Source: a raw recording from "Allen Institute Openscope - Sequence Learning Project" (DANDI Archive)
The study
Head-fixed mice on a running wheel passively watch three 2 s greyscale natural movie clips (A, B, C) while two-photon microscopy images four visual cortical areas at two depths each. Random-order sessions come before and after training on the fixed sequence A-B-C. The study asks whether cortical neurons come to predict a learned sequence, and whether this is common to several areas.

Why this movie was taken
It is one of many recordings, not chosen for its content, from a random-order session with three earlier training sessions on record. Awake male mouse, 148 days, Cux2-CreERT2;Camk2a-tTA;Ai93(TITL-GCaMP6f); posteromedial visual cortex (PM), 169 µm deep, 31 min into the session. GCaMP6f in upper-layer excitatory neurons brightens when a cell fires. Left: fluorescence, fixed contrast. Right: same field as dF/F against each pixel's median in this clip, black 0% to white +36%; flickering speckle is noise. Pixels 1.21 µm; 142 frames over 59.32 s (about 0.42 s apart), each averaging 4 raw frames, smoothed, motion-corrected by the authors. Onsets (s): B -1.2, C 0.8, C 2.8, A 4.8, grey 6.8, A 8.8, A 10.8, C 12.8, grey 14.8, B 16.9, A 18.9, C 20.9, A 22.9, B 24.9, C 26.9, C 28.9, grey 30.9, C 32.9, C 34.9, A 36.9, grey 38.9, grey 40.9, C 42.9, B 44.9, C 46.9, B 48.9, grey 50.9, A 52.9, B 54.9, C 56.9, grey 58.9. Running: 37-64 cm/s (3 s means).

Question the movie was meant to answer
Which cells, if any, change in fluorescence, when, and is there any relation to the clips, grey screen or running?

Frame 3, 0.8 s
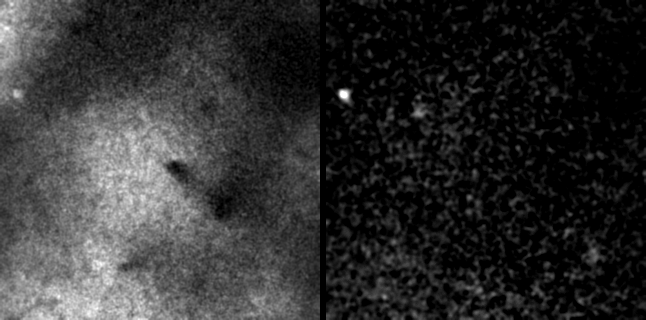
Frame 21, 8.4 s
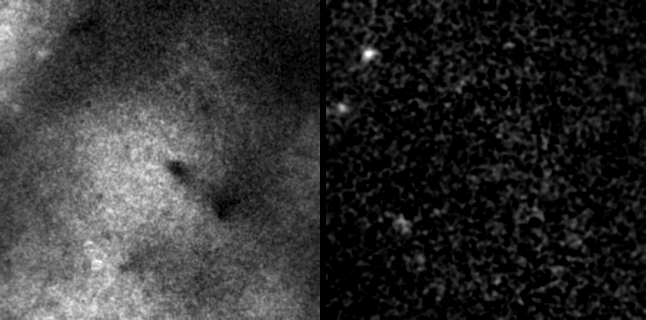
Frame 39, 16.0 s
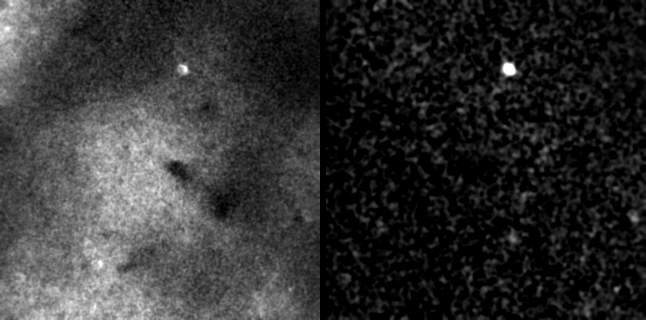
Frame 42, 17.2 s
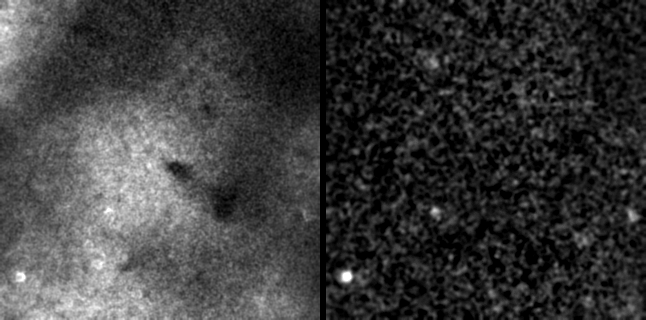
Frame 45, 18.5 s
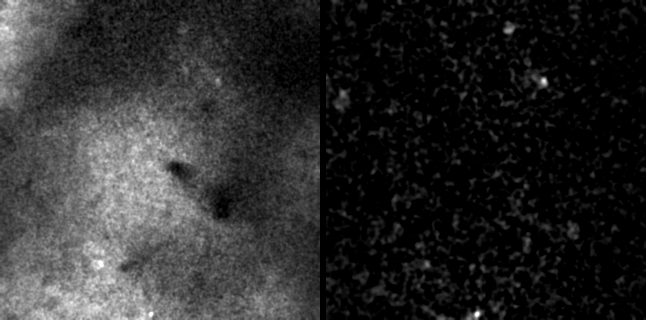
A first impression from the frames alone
A neuron fires at every B-to-C change, the trained transition, and is mostly quiet at other C onsets. Seen: one site is faint at 0.8 s and raised at 1.3, 26.9-27.3, 47.1 and 57.2 s. C began at 0.8, 26.9, 46.9 and 56.9 s, and each of these Cs followed B. They are all four B-to-C changes in the clip. The earlier notes call the site quiet at most other C onsets and did not sort these events by preceding clip. At 26.9 s it is already raised as C starts, so C's images can hardly have begun that rise. Inference: it may respond to B's last scenes with a delay, to the conjunction of B and C, or in anticipation of C, which followed B in training. Delayed late-B drive is the simplest reading, and a faint source at about this site at 50.9 s, as B gives way to grey, favours it. If B-offset drive fails, this would be a candidate sequence-dependent cell, which the summary says the movie does not show. Only four events exist and the cell was picked after the fact from many.

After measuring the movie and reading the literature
One neuron flashes when clip B becomes C
In one minute of a mouse watching shuffled movie clips, one visual-cortex neuron flashed strongly at all four B-to-C changes and weakly at several others, which an ordinary reaction to the change on the screen could explain without memory of the trained order.

What cannot be settled comes first: the clip images, the full session and the pre-training session were not available, and four events in one movie cannot separate a learned pair from a visual step.

What is seen is firm. In upper-layer PM of a running mouse, 1 of 68 active sites brightens 15-22% at 4 of 4 B-to-C changes. Peaks are 6.7-9.4 noise units, the largest elsewhere is 4.4, and outside the first second after a cut nothing exceeds 1.9. Motion, global brightness, saturation and the late-C neighbour do not produce it. Shuffled labels give p = 0.0002 for B-to-C alone, 0.001 when any type with at least three events may be picked, but 0.087 when types with two may.

The cell is not exclusive. The trace also rises at the two other changes after B and at 3 of 3 C-to-C, while 0 of 4 C after A or grey exceed the off-window maximum. The B-to-A spot does not stand above image noise. So the outgoing and incoming clips both seem to matter, and late-B drive alone is too little: at the second frame B-to-C stays high where B-to-A and B-to-grey have fallen.

A step from one image to the next plus a firing threshold fits this (R2 0.92-0.94) and predicts left-out events better than a plain sum (0.85 against 0.73). With every B-to-C event withheld it predicts 5.6-7.3 against 7.5 observed. But those data set only a floor, with no ceiling, and a table of clip pairs does about as well. The ordinary account is sufficient, not proven. Anticipation is not supported: no clear rise precedes any of the four cuts, within the 0.42 s averaging.

In fixed-order training four days earlier, ten B-to-C changes gave 0.64% on average (p = 0.11), though an added response of 1.5% or more was recoverable. This looks like evidence against a trained-pair cell, but the neighbouring late-C cell, which fired at 11 of 11 Cs in the main clip, fired clearly at only 2 of 10 there, both while the mouse ran. Running state may therefore set the gain; that is inference, and our cell was weak at those two Cs too (0.5 and 4.6%). Two other movies with three B-to-C changes each held no such cell.

The record reports no such result and no paper was found. The nearest opened work, PMC10849505, trains V1 on grating sequences and finds activity gathering near transitions. What is left as new is one PM cell graded by both clips at a cut.

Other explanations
1. Late-B drive alone: about 10%. For: first-frame z at B-to-A 3.2 and B-to-grey 4.4 resembles B-to-C at matched time (4.5, 6.7). Against: next frame 1.2 and 1.5 against 7.1 and 5.3; 3 of 3 C-to-C respond.
2. C-onset cell suppressed by recent history: about 3%. 0 of 4 C after A or grey exceed the off-window maximum.
3. Learned or pair-specific cell: about 12%, not excluded. For: B-to-C exceeds the additive prediction (5.0 withheld). Against: a threshold suffices; no clear response in training. The training evidence is weak because the neighbour was mostly silent there too.
4. Anticipation of C: under 3%. No clear rise before any of the 4 cuts, at 0.42 s resolution.
5. Selection from many cells and types: about 7%. p = 0.001 or 0.087 depending on the rule.
6. Motion, monitor light, neighbour bleed-through: excluded by local ratio, spot shape and r = -0.04.
Running is 37-64 cm/s throughout the main clip, so it does not sort these events.

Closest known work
Nearest opened: PMC10849505 (passages). Same: L2/3 excitatory calcium imaging before and after training on a fixed sequence, activity concentrating near element transitions. Differs: 250 ms gratings, V1, population measures, no significant substitution errors. Left as new: one PM cell graded by both outgoing and incoming natural clip, in a single minute.
PMC12803279 (opened, passages): V1 local/global oddball; separates preceding stimulus from learned order. Differs: five-item oddball sequences, V1, surprise rather than preference for a trained pair.
PMC8397750 (opened, passages): V1 responses to natural movies are sparse, well-timed episodes whose gain varies over weeks. Differs: continuous movie without cuts.
PMC7043888 (opened, passages): image-change task; analysis window allows off responses. Differs: flashed images and task; no clip-pair selectivity in the passages read.
PMC9072422 (not opened, abstract): ON/OFF domains in mouse V1.
PMC9981605 (not opened, abstract): unexpected transitions enhance V1 orientation gain, unlike preference for a trained pair.

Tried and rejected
My first report guessed a type-corrected p of about 0.003; the test gave 0.001 (types with 3 or more events) or 0.087 (2 or more), so that figure is withdrawn.
Surround ring that included the neighbour: redone with masking, result unchanged.
Training clip: registration NCC 0.957 at -3, +2 px; 30 of 44 strong main sites have a counterpart within 6 px, 6 by offset control. Site mean over 10 C onsets 0.64%, null-site SD 0.42, p = 0.11, against 10.9-14.1% in the main clip. Added fake responses of 13, 6.5, 3 and 1.5% were recovered as 13.4, 6.9, 3.5 and 2.1%, so a response like the main clip's would have been seen. Per event: 4.6% at 18.8 s (running) and 3.3% at 36.8 s (still) are the largest; 0.5% at 12.8 s (running). Their spot is 8.1% against background max 6.4%, chosen after the fact.
The late-C neighbour, main clip: z 5.1-16.5 at 11 of 11 Cs; training: 8.9 and 6.9 at 12.8 and 18.8 s (running), 2.0 or below at the other 8. I had used the training negative against the cell; it is now treated as weak.
A table of means per clip pair gives leave-one-out R2 0.82 on the 24 events with a repeat; not directly comparable with 0.85 on 29, so a pair-specific description is not beaten.

